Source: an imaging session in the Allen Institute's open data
# Three states in five minutes: how interneuron activity shifts across the upper layers of mouse visual cortex

For two minutes, the inhibitory neurons in a small column of one mouse's primary visual cortex rise and fall together, about once every four seconds. The deepest cells swing the furthest. Roughly every third wave, about a third of the cells split into two camps. Those that brighten lie mostly at the top and bottom of the column, and those that dim lie mostly between. Then, within about four seconds, the regime ends. Most interneurons in the upper 170 µm more than double their calcium signal and stay high, while those near 300 µm gain only about a quarter.

These events come from a recording of 608 interneurons that lasts just 288 seconds and cannot be matched to any stimulus or behaviour. It does show how differently the layers of one inhibitory network take part in each cortical state.

## The cells and the recording

Cortical inhibition comes from several families of neurons. Parvalbumin (PV) cells mostly inhibit the cell bodies of excitatory neurons, and somatostatin (SST) cells inhibit their dendrites. Cells that make vasoactive intestinal peptide (VIP) chiefly inhibit other interneurons, and are concentrated in upper layer 2/3. Layer 1 has its own interneurons, many marked by the gene Ndnf, which lie among the dendritic tufts that receive long-range input. In auditory cortex these cells give the tufts a prolonged form of inhibition (Abs et al., 2018, Neuron).

The families respond differently to arousal. In visual cortex, VIP cells and the Lamp5 family, which includes most layer 1 cells, are on average more active during running. PV cells are more active during synchronized rest (Bugeon et al., 2022, Nature). A change of state should therefore alter where inhibition comes from as well as how much there is.

The mouse was a five-month-old female whose inhibitory neurons carried the calcium indicator jGCaMP8s, without distinction of family. A two-photon microscope sampled eight planes, each 400 µm square, 10.7 times a second. I group them as top (50 and 85 µm deep, roughly layer 1; 145 cells), middle (133 to 242 µm, layer 2/3; 326 cells) and deep (286 and 322 µm, near the border with layer 4; 137 cells). Cells that may have appeared in two planes are counted once.

The session was an early stage of training, in which the mouse earns water by licking when a grating changes orientation. The task log covers an hour, but the calcium traces hold under five minutes of frames, which I take to be consecutive. No placement within that hour gave a convincing match to gratings, licks or running. Taken as the opening minutes, population activity has a correlation of −0.01 with running speed. The traces may come from outside the task altogether. What was on the screen is unknown, so I cannot call the activity either spontaneous or evoked.

## Three states

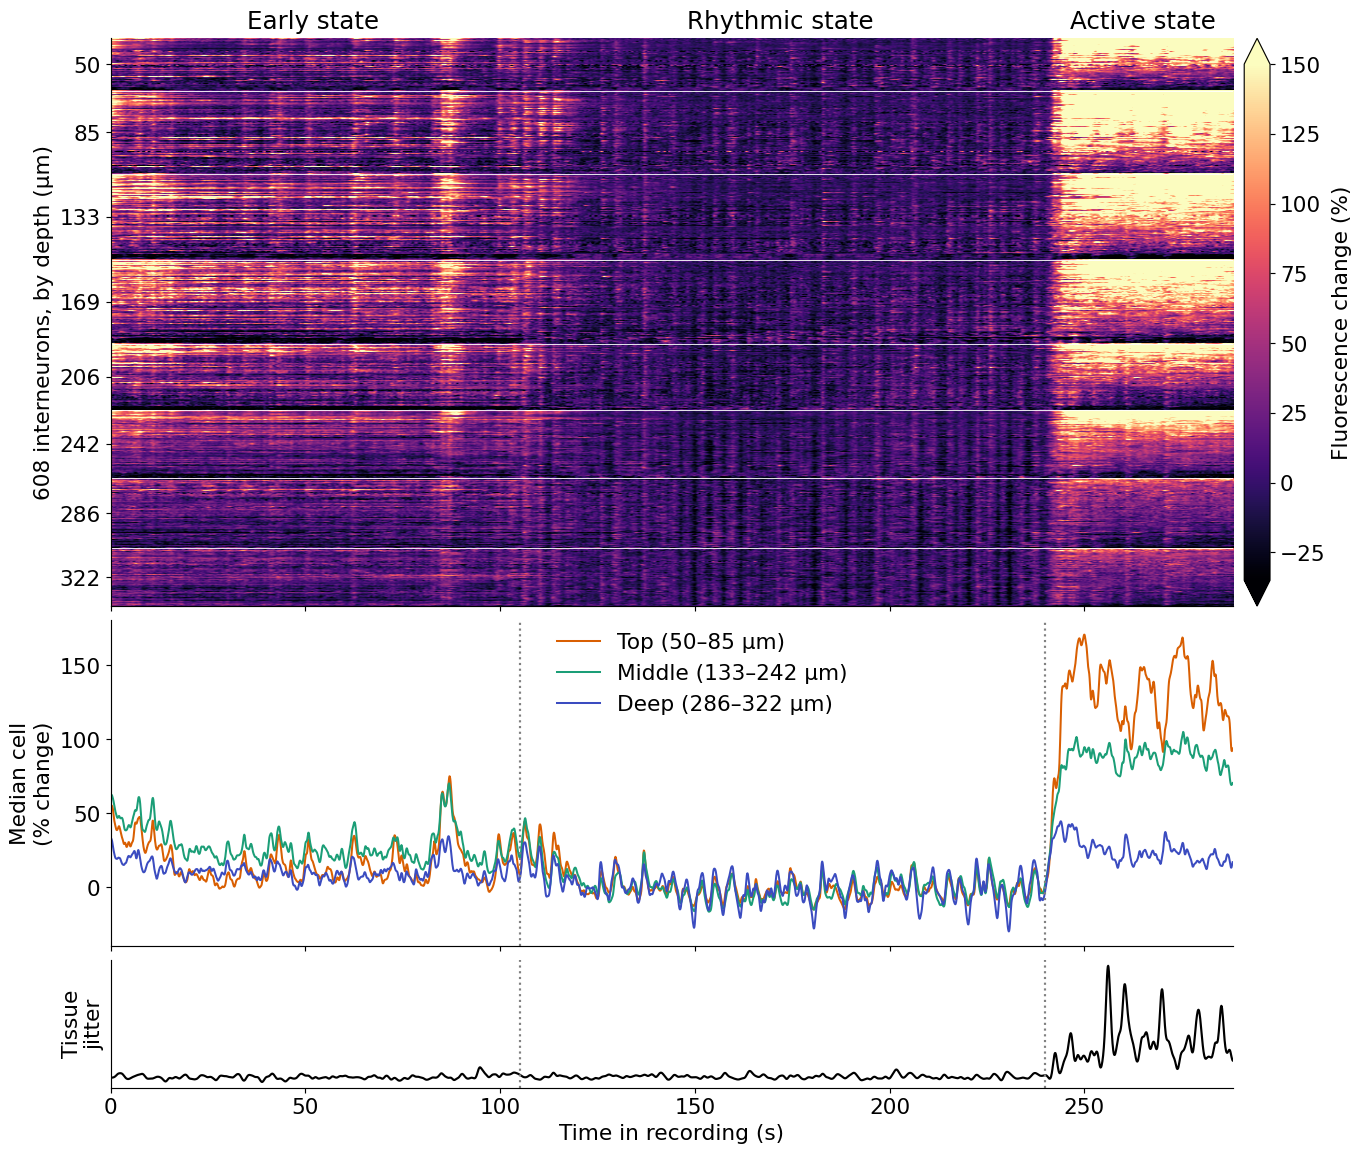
The figure shows every cell, ordered by depth, above the median trace of each depth group. Throughout, percentages are changes in fluorescence from a cell's own mean in the rhythmic state.

In the **early state**, up to about 105 s, activity is moderate and irregular. The median cell starts at +33% and levels off at +16% between 20 and 80 s. From 105 to 120 s the network settles into the **rhythmic state**, in which activity is lowest and most synchronized. At 240 s it enters the **active state**, with the median cell at +69%, and remains there for the last 48 s.

The bottom trace gives the only clue to behaviour. It measures fast flicker that brightens some cells and dims others in different planes at once, as happens when the brain shakes. This jitter is nearly absent for four minutes. It appears about two seconds after activity starts to climb and persists to the end. The mouse probably sat still and then began to move. During the logged task it ran 93% of the time and never paused for more than 66 s, which is another reason to think the traces come from a different period.

My reading is that the three states are alert stillness, drowsy rest and locomotion. They resemble the three states that Bugeon and colleagues defined with behaviour measured. Here those labels are an inference, and each state occurred only once.

## The active state recruits the upper layers

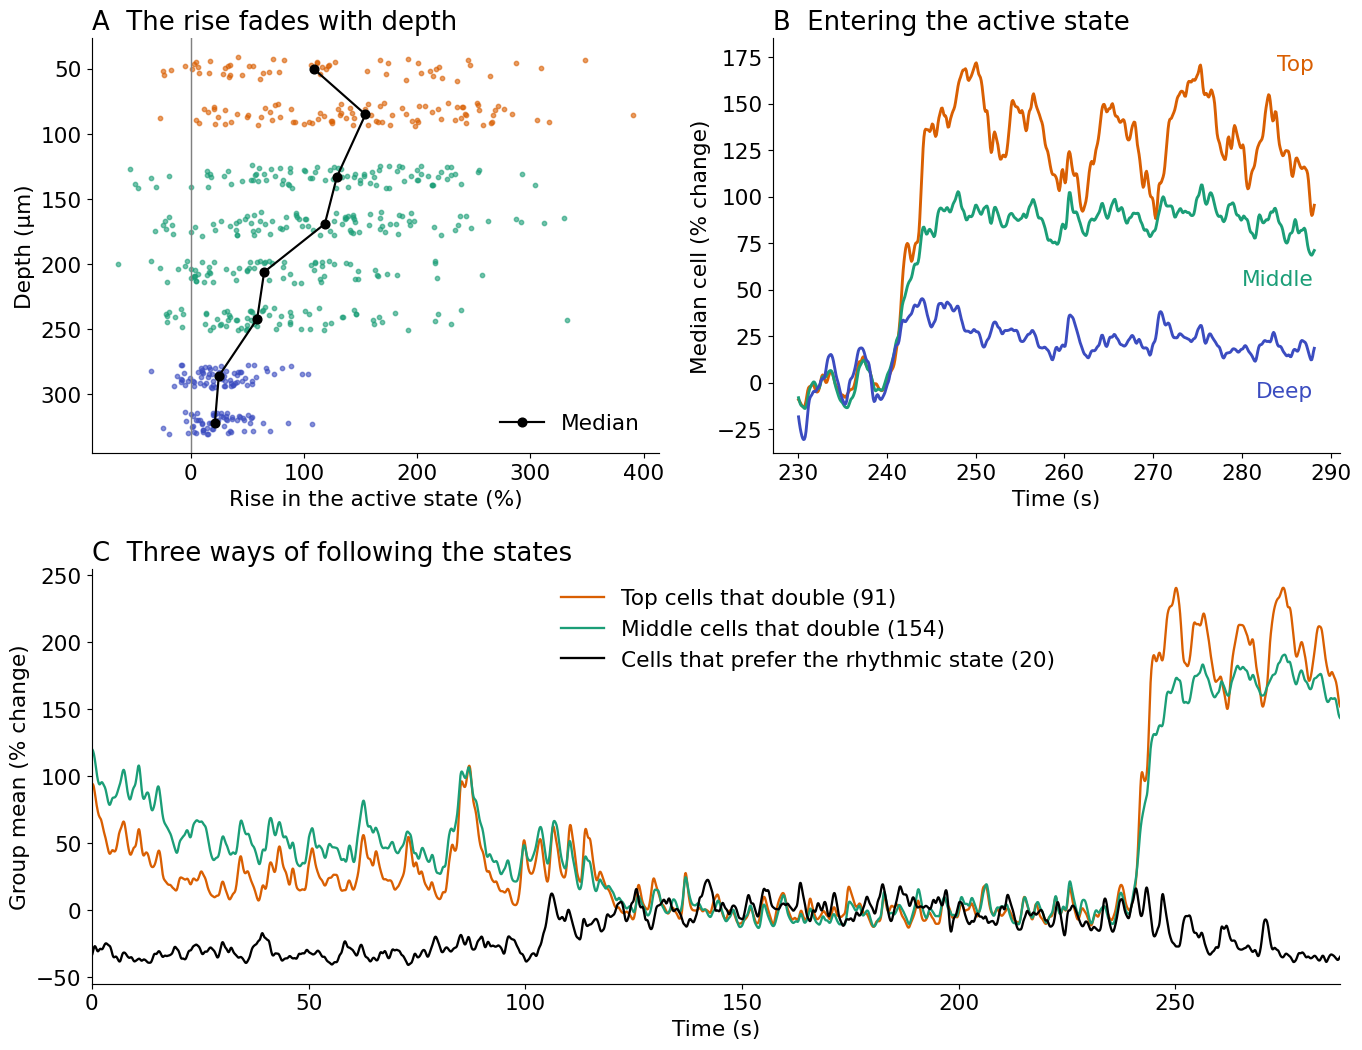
The rise depends steeply on depth (panel A). Between 50 and 169 µm the median cell gains 127%, and 197 of 327 cells at least double. At 206 and 242 µm the median gain is 62%, and a third of cells double. In the deep planes it is 23%, and only 2 of 137 cells double. Depth sets the range more than it fixes the response, since the middle half of the upper cells spans gains from 58% to 194%.

The time course differs too (panel B). All depths begin to climb together. Deep cells reach about +42% within four seconds and then sag to +18% by the end. Middle cells reach +89% and hold almost all of it. Top cells climb in two steps, about two seconds apart, to +140%.

Tissue movement is an unlikely cause. A shift of focus should dim about as many cells as it brightens, yet more than nine in ten brighten, and cells gain alike whichever way the jitter pushes their signal. Poorer visibility at depth does not explain the gradient either. Among cells that stand out equally from their background, upper cells gain 112% and deep cells 18%. The exact percentages depend on how baseline and background light are defined, but the upper cells' gain was at least three times the deep cells' under each definition tried.

The probable mechanism is neuromodulation acting on a mixture of cell types that changes with depth. Cholinergic axons in cortex stay active throughout locomotion (Reimer et al., 2016, Nature Communications), and interneuron types that prefer arousal express more excitatory acetylcholine receptors (Bugeon et al., 2022). Those types are common near the surface. If the calcium reflects firing, the active state should bring much more inhibition to dendritic tufts and to other interneurons, with a smaller change in the inhibition supplied by deep cells. The gradient in firing could be gentler, because cells that fire steadily at rest start bright and have less room to rise.

## Middle cells hold a standing level that top cells mostly lack

The top and middle cells that double look alike when the active state is simply compared with the rhythmic one. The early state separates them (panel C). Among these cells, the median middle cell already sits at +45% in the early state, about 27% of its eventual rise. The median top cell sits at +16%, only 7% of its eventual rise. Middle cells thus carry a standing level of activity that drains away as the rhythm begins. Top cells mostly stay low and make brief excursions.

The largest excursion comes at about 85 s, lasts some five seconds and brings little jitter. It lifts top cells by a median of 38%, middle cells by 30% and deep cells by 15%. The cells it lifts most tend to be those recruited by the active state more than two minutes later. The rank correlation is 0.54, higher than for any comparison stretch of the early or rhythmic states (at most 0.41). Part of the active pattern can therefore appear with no sign of sustained movement.

Within the active state, top cells keep fluctuating. They swell five times, 6 to 10 s apart, and half of them follow this swell closely, against about one in eight deep cells. Five cycles are too few to establish a rhythm.

My guess is that the middle group is rich in VIP cells that report a sustained level of alertness. Layer 1 cells may need stronger drive, and then track its moment-to-moment changes, such as variations in running effort.

## A few cells prefer the low state

Only 32 cells, about 5%, dim by more than a tenth in the active state. Twenty of these were also that dim in the early state, compared with 7% of all other cells. These twenty are most active when the rest of the network is least active (black trace in panel C). Eighteen lie in the middle planes. Their median level is −33% in the early state and −23% in the active state. With no correction for light from surrounding tissue, these levels shrink to −18% and −5%, and fourteen cells remain dimmer in both states. Their early quiet is thus firmer than their dimming in the active state, and the size of the group is uncertain.

Their timing is asymmetric. As a group they switch on within about three seconds, around 105 s, well before the other middle cells finish declining at about 120 s. When the active state arrives, they take about 15 s to fade. Because they brighten while their neighbours dim, bleaching alone cannot account for the entry into the rhythmic state.

They could be SST cells released from inhibition by VIP cells, although their abrupt early onset fits poorly with a passive release. Rare long-range SST cells that express Chodl are known to be active in low arousal and to promote synchrony (Ratliff et al., 2026, Nature). Those make up under 1% of inhibitory neurons, so they are unlikely to account for all of a group that makes up roughly 3%. A change in the visual scene at 105 s could also have switched these cells on.

## Slow waves carry nearly every interneuron

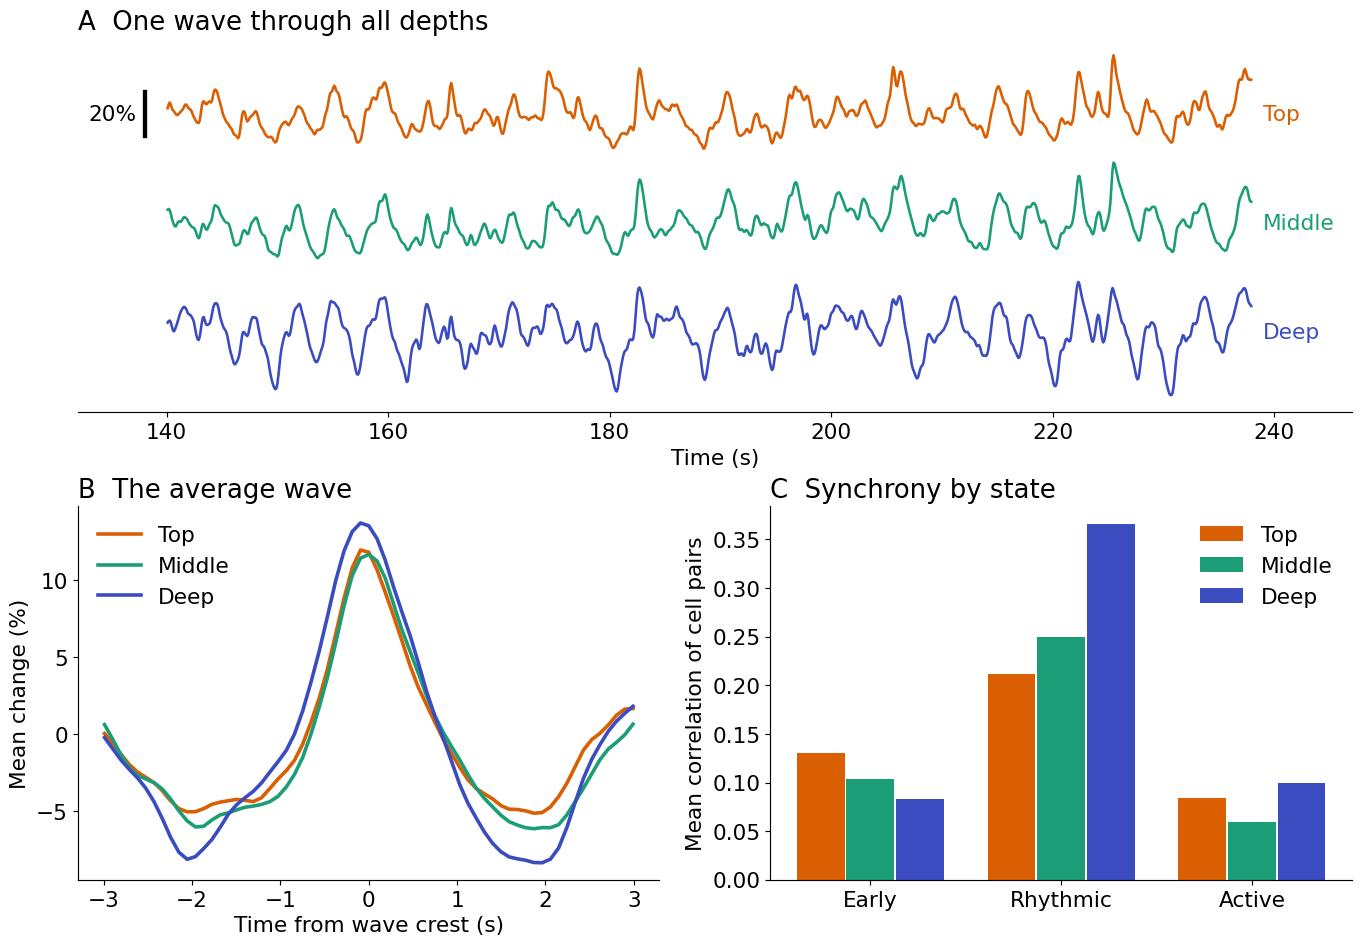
The rhythmic state contains 27 waves in 118 s. Their power peaks at 0.27 Hz and the median interval is 4.0 s. Single intervals range from 2.2 to 8.0 s, a looser beat than a fixed periodic stimulus would be expected to give. A typical wave lifts the population by 20% from trough to crest. About 84% of cells rise on it, against 49% when their traces are shifted in time.

Over the whole state, 92% of cells follow the wave measured in other planes more closely than chance allows. Even with all of the surrounding tissue's signal subtracted, 77% do. For fluctuations lasting about one to seven seconds, the mean correlation between pairs of cells is 0.25, compared with 0.10 in the early state and 0.06 in the active state. The stricter subtraction lowers these to 0.14, 0.05 and 0.03 and preserves their order. On this timescale, interneurons are most alike when they are least active.

The wave covers the whole imaged column. Pairs more than 300 µm apart are as correlated as pairs within 75 µm (0.27 for both, within a plane). The eight depths move within about a tenth of a second of each other, and no sideways travel is detectable.

Its depth profile is a milder reverse of the active state's. The median swing is 24% in deep cells and 16% in top cells. Deep cells show pronounced troughs, whereas top cells show peaks above a flatter floor (panel A). Deep cells thus seem to fire continuously and pause, while top cells idle and are briefly recruited. This also shows that deep cells can signal well, despite their weak response to the active state.

The likely source is a shared fluctuation in excitatory drive, from the thalamus or the local network, which interneurons follow. Calcium is slow, so each wave may be the envelope of faster electrical events. Changes in blood volume could add to the optical signal, and were not measured.

## About every third wave, a third of the cells take sides

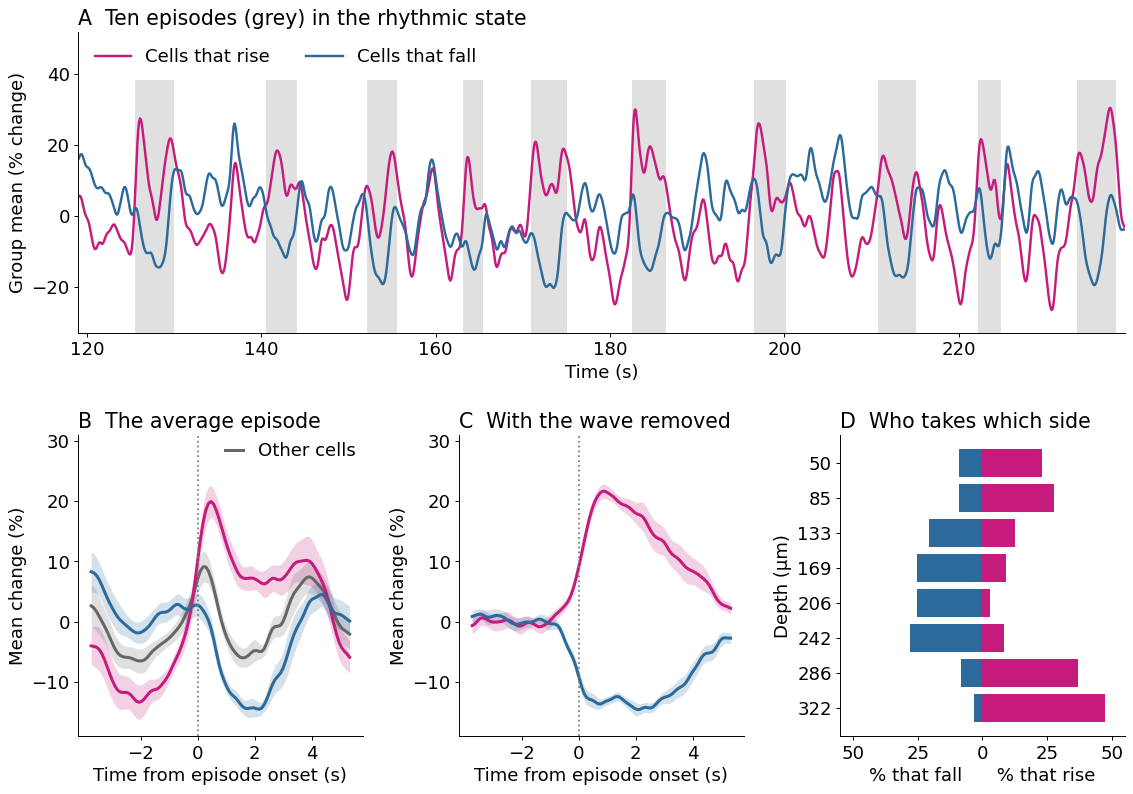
A second, slower pattern runs through the rhythmic state (panel A). Ten times, at a median interval of 11.4 s (range 7.7 to 15.2 s), part of the population divides for about 3.7 s. During these episodes about 120 cells rise, by a median of 16%, and about 100 fall, by a median of 11%. Each cell was judged against episode times taken from other planes, and chance would give about six cells in all. The pattern across cells repeats between the first and second halves of the state, with a correlation of 0.87.

The two sides are layered (panel D). In the deep planes, 42% of cells rise and 7% fall. In the middle planes the balance reverses, with 8% rising and 25% falling. At the top it reverses again, with 26% rising and 9% falling. Both kinds of cell are present at every depth, and most members of both groups also follow the four-second wave. Jitter barely changes during episodes, and the split survives full subtraction of the surrounding signal.

Episodes usually start on the upswing of a wave. The rising cells therefore peak near its crest, about half a second after onset, and the falling cells reach their minimum in its trough, at about two seconds (panel B). With the wave removed, the two groups move together, reaching half of their change within about 0.2 s of each other (panel C).

The episodes are not small versions of the active state. Cells that rise in them gain only 35% in the active state, partly because many lie deep. Cells that fall in them gain 84%, much like the cells that take no part (86%). The falling cells stand out more in the early state, when they were well above their rhythmic level (+29%, against +4% for the rising cells and +18% for the rest).

One possible mechanism is a burst of input to layers 4 and 1, both of which receive thalamic axons. It would drive interneurons there, which would in turn suppress steadily active cells of layer 2/3. The falling cells show no lag that would support such a relay, although a synaptic delay would be too brief to see, and they might simply be losing excitation. The trigger is unknown. The spacing resembles that of grating changes in the task, but the sequence of intervals matches no stretch of the log better than reshuffled intervals do. An internal cycle, eye movements and unlogged visual events all remain possible.

## Dense activity, and two comparisons with earlier work

Almost no interneuron stands apart. Only 3 of 608 follow none of the waves, the episodes or the switch to the active state, although silent cells could escape detection in so short a recording. Few cells have traces dominated by rare, large transients: in the rhythmic state only eight have a skewness above 2, and the median falls from 0.8 at the top to 0.2 in the deep planes. The most active tenth of cells supplies 38% of inferred firing in the rhythmic state and 24% in the active state. That estimate can miss steady firing, and in brightening above each cell's own floor the two shares are similar (25% and 22%). Such density is expected of cells that fire steadily and pool input from many neighbours.

Two results from earlier work fit only loosely. First, Bugeon and colleagues found that subtypes more active during running are less locked to the resting oscillation. Here, with subtypes unknown, that trade-off appears between depths but hardly between individual cells. The rank correlation between wave-following and active-state gain is only −0.14. It changes sign from plane to plane and vanishes (−0.03) with stricter background subtraction. Many of the same cells take part in both regimes. The four-second wave may simply be a different phenomenon from the oscillation they studied.

Second, if the deep cells are largely PV cells that prefer synchronized rest, many should dim in the active state. Most instead brighten modestly. That agrees better with the finding that running activates most PV cells even in darkness, and that its effect on SST cells depends on visual input (Pakan et al., 2016, eLife). With cell identities and screen content unknown, this recording cannot settle the difference.

In this one column, deep interneurons mainly follow fluctuations lasting seconds. Many middle cells hold a level that tracks the prevailing state, and top cells reserve most of their range for the most active one. Whether these roles map onto PV, VIP and Ndnf cells is a guess that molecular identification of the same neurons could test.

